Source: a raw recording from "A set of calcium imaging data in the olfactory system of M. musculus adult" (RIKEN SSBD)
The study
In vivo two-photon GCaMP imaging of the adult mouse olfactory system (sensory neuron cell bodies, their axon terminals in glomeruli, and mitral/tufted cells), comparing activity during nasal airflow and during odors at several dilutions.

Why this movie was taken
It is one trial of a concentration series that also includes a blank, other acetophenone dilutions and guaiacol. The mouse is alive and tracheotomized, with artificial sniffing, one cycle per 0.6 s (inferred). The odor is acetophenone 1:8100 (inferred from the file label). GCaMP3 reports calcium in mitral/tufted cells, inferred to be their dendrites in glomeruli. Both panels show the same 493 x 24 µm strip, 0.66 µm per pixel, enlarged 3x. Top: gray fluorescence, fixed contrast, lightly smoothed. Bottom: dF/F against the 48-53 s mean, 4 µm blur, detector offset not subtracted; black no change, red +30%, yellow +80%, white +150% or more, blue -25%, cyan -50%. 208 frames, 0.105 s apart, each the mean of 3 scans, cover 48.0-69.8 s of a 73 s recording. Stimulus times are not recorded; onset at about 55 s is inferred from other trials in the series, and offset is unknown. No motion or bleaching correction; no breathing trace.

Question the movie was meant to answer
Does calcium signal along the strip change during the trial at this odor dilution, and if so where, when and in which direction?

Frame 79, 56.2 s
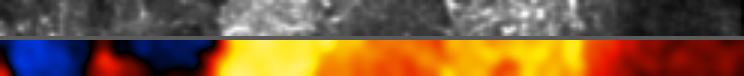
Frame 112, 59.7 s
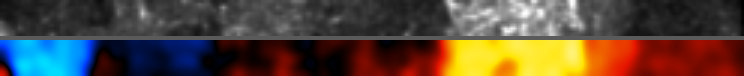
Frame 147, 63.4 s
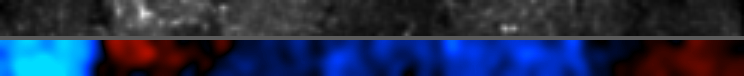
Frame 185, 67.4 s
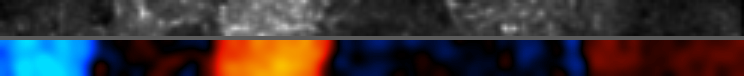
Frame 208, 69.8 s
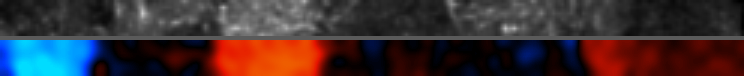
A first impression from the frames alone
A glomerulus that had stopped responding becomes excited again after the probable odor end. Seen: the third glomerulus falls from about +150% to near baseline by 59-60 s, dips below it around 62 s, then brightens across its full width from about 64 s. It holds near +60% with sniff pulses from 66 s and eases slightly by 69.8 s. From my notes: this also occurs at 1:2700, later at 1:900, and not in the blank. Inference: release from adaptation or inhibition could let airflow drive it harder than before odor, or washing-out odor could fall back into its effective range. Growth over several sniffs suggests a slowly recovering variable, not a single off-spike.

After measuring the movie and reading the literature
One glomerulus lights up again after odor ends
In the smell centre of one living mouse, in all three acetophenone trials examined, an odor-sensitive spot flared, faded within seconds and then lit up again about two to five seconds after the odor seemed to stop, timed within each sniff more like its odor response than its clean-air response; leftover odor is a likely but untested cause.

The deciding tests could not be run: there is no odor trace, valve record, airflow stop or image of sensory terminals. What follows separates what is seen from its untested cause.

Seen: the third glomerulus becomes active again in 3 of 3 acetophenone trials and in 0 of 1 blank. At 1:8100 it rises to +191% in the first second of odor, falls to near baseline by 61-62 s, dips to about -25% at 62.1 s, and from 63.5 s grows over several sniffs to about +70% at 67 s before easing. The rise fills the glomerulus and stops at its borders, without measurable lateral drift or clipping. Taking odor end from the fall of the fifth glomerulus, return follows by 1.7, 2.2 and 5.4 s as odor gets stronger. Averaging three scans cannot produce a change in one glomerulus only.

Sniff phase was used to separate the reader's two ideas. Acetophenone advances this glomerulus by about 90 degrees from its airflow phase. Because absolute phase depends on the assumed sniff frequency, I compared glomeruli within the same windows. The late lead is 35-85, 47-73 and 61-81 degrees in the three trials, and within 11 degrees in the blank. Stronger modulation alone usually does not do this: 8 of 12 other strengthened cases shift by 26 degrees or less, and the other four are acetophenone responses during odor. Guaiacol's weak late rise lies near airflow phase.

Residual odor acting on recovering input is my preferred explanation, at about 50%. The first glomerulus offers a parallel: excited even in the nominal blank, perhaps by trace odor, yet silenced for many seconds in all three acetophenone trials. Truncated sensory output at high odor is a described mechanism.

Evidence against is real. The far fourth glomerulus keeps a lead of the same kind after odor while at or below its baseline, so a lead can exist without excitation. It also fails to return despite a similar decay in odor. The dip before the return and uneven delays do not fit washout alone. Odor-free release is thus about 33%.

The source paper was not found, so whether it plots this trial is unknown. The nearest opened paper reports glomerulus-specific post-odor activity in flies. New here, in one mouse and one glomerulus, are the delay that lengthens with concentration and the odor-like sniff phase. A photoionization trace at the naris, or airflow stopped just after odor, would decide it.

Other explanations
1. Release of airflow drive from adaptation or inhibition without odor (the reader's first option): about 33%. For: gradual growth, preceding dip, and g4's lead without excitation. Against: g3 late phase is well ahead of its airflow phase in 3 of 3 trials; subtracting an unchanged airflow component still leaves leads of 96, 71 and 111 deg; g5, recovering at the same time, is near its airflow phase. Deciding test, airflow stop or clean flush, not available.
2. Bulbar OFF excitation or disinhibition by neighbors: about 10%. Against: onset seconds after offset, growth over several sniffs, strong sniff coupling. It could contribute.
3. Second odor pulse or delivery fault: about 4%. Against: g4 and g5 stay below baseline, onset shifts with concentration. No valve record.
4. Drift, focus, bleaching, clipping, neighbor light, averaging or display: about 3%. Against: negligible lateral shift, no late clipping, sharp borders, 3 of 3 trials, not in the blank. Averaging three scans leaves about 5.7 frames per sniff and applies equally to all glomeruli and the blank, so it cannot create a g3-only rise or lead. The excerpt ends at 69.8 s, so decay is cut off. Axial motion is not directly measurable.

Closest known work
Nearest: PMC5960692 (opened by passages): fly sensory axons and projection neurons show reproducible, glomerulus-specific post-odor calcium patterns unlike the odor pattern, with residual odor cleared by suction. Same: glomerulus-specific post-odor activity. Left as new here: a mouse mitral/tufted glomerulus, return delayed longer at higher concentration, and a sniff-phase lead like that in odor.
PMC3578271 (opened by passages): OFF responses in mouse juxtaglomerular neurons, transient at offset. Differs: cell type; not a delayed, sniff-locked return over seconds.
PMC6045664 (opened by passages): sensory firing truncated at high odor through Ano2-amplified depolarization and sodium-channel inactivation. A possible mechanism for the silence; no post-odor return in passages read.
PMC8059884 (opened by passages): adapting, suppressive and prolonged glutamate input to mitral/tufted dendrites. No re-excitation in passages read.
PMC3610170 (opened by passages): apparent offset responses from sniff bursts in awake mice; the fixed 0.6 s rhythm here argues against this.
PMC5517565 (opened by passages): bulb input and output across concentration; no late return in passages read.
PMC5719977, PMC11908152 (opened): no match for offset or rebound terms.
PMC4585128 (abstract only): habituation after 30 s odor and reduced peripheral input.

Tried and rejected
- Lateral drift, clipping and light spread: negligible for the late rise.
- Sniff-rate change: period about 0.60 s before and late in every trial.
- Absolute late phase: rejected as sole evidence. Changing the assumed frequency from 1.660 to 1.670 Hz moves the g3 shift by about 60 deg (1:8100: -89 to -29; blank: -41 to +20), so same-window differences between glomeruli are used instead.
- In guaiacol the g3-g6 difference also shifts by 49-84 deg, but g6 is itself strongly odor-driven and shifted there (+71 to +97 late); against g5 it is 4-25 deg and against g2 it is 7-32 deg in the other direction.
- Amplitude alone as cause of phase lead: not general (8 of 12 other cases small), but not excluded for g3.
- Phase lead as proof of odor: rejected, because far g4 keeps a lead while suppressed.
- Exponential washout alone: rejected as complete (dip, uneven delays).
- Another dilution (movie 2): not in the list.
- Resting brightness across trials not compared, because per-movie display contrast could not be ruled out.

